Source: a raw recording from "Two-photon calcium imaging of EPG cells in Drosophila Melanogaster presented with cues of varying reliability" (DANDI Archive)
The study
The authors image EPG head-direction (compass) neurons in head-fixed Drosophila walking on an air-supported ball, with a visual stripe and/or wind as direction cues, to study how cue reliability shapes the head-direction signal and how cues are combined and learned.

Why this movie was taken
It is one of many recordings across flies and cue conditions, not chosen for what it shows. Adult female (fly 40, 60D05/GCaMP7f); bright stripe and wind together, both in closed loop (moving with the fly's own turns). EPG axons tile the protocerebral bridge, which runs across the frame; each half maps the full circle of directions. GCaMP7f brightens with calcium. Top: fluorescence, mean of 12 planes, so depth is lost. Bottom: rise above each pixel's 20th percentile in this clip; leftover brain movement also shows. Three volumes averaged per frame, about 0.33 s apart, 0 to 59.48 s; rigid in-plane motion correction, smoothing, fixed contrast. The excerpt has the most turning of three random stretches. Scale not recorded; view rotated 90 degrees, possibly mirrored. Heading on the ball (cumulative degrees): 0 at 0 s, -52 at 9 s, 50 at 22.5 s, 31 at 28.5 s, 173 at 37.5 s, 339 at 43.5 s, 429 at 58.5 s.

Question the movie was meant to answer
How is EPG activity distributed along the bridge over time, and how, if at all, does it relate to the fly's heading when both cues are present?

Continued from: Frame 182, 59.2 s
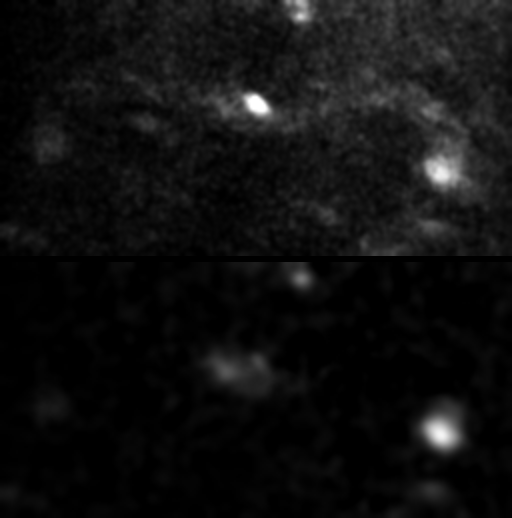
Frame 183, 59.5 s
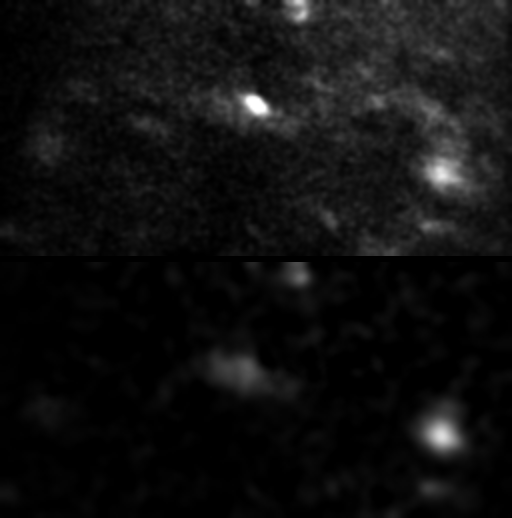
The EPG bump holds its position over these last 0.3 s. Calcium remains highest at the stronger half's lateral end, with a weak partner around the midline and quiet axons between them. The slight dimming of the lateral patch and the small redistribution beside the midline are no larger than ordinary flicker, so neither shows a turn. Recurrent excitation and inhibition, together with the agreeing cues, are probably holding the ring state.

Across the clip, activity stays mostly confined to one zone per half, and the paired zones shift together, usually agreeing to within about 5 degrees. Read from both halves, the bump has rotated about 450 degrees while the fly turned 429, and it repeats even the small reversals, at 7.5 to 12 s and at 55.6 s. That shows a heading signal with a largely stable offset. It is not exact: the typical mismatch is about 15 degrees, the bump runs roughly half to one glomerulus behind between 36 and 45 s, and when weak it swings ahead near the seam. Lag, uneven spacing or labelling of glomeruli, or real drift could each explain these mismatches.

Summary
EPG neurons hold a heading estimate as one calcium bump on the ellipsoid-body ring, which their axons copy into each half of the bridge. In other work, recurrent excitation and inhibition sustain the bump, PEN neurons rotate it [PMC5440168] and ring neurons anchor it to cues; none of these is imaged here. The bump began in the stronger half's medial-to-middle zone, sharpened at 7.5 s during a turn and stepped laterally by 8.5 s, then reversed as the fly turned back. It dipped at 12.1 s and, after wavering, crossed the ring's seam by 17.6 s. It stayed weak near that half's lateral end until about 29 s, while heading hardly changed. It then strengthened as turning resumed and rotated through successive EPGs, chiefly from 36.6 to 43.8 s, returning close to its starting zone. It stalled at 45.1 s when the fly stopped turning, collapsed by 46.7 s, crossed the seam again by 51.6 s and, after one step back with a short turn at 55.6 s, remained there to 59.5 s. The two copies moved together.

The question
EPG activity usually occupies one zone per half, spreading or splitting when the bump is weak, and it tracks heading. Read from both halves, the bump rotated about 450 degrees while the fly turned 429, with a slope near one. Its 1.5 s steps correlate with the fly's turns (r about 0.74, against at most 0.19 when the turns are shifted in time), so the match is not just a shared trend. Small reversals are repeated, at 7.5 to 12 s and at 55.6 s. The typical mismatch is about 15 degrees, with the bump up to about one glomerulus behind near 43.5 s and swinging ahead near the seam when weak. In one stretch of the same fly with wind alone, tracking was poorer (r about 0.35), but another fly with both cues was also looser (0.5). One clip therefore cannot say which cue matters, and agreeing cues cannot separate stripe, wind and self-motion.

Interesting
1. Bump amplitude can change without a change of place: from 43.8 to 45.1 s the peak fell by about a third at nearly one position, just after turning stopped. Drive to the ring may vary with turning or arousal, although over the whole clip the link between amplitude and turning speed vanishes once bump position is allowed for. I am confident of the change, not its cause. Forward speed and a calcium-insensitive reference signal, compared at matched positions, would test this.

2. Both collapses (12.1 and 46.7 s) came near one bump position and preceded wavering across the seam. In this fly's wind-only recording, summed bridge activity was also lowest around this position and the seam, which favours poor labelling or sampling of EPGs there; weak drive may still let neighbouring states compete. Confidence is moderate for the position effect and low for the cause of the wavering. Recording the ellipsoid body alongside the bridge, over many laps, would separate these.

3. From about 36 to 45 s the bump ran roughly half to one glomerulus behind the fly, still did so after turning stopped, and closed the gap only as it weakened at 46.7 s. Across the clip the mismatch does not scale with turning speed, so a fixed delay is not enough. Reduced gain in fast turns later corrected by cues, or uneven glomerulus spacing, could explain it. Confidence is moderate that the gap exists, low for its cause. Many fast turns in both directions, through the same positions, would tell these apart.

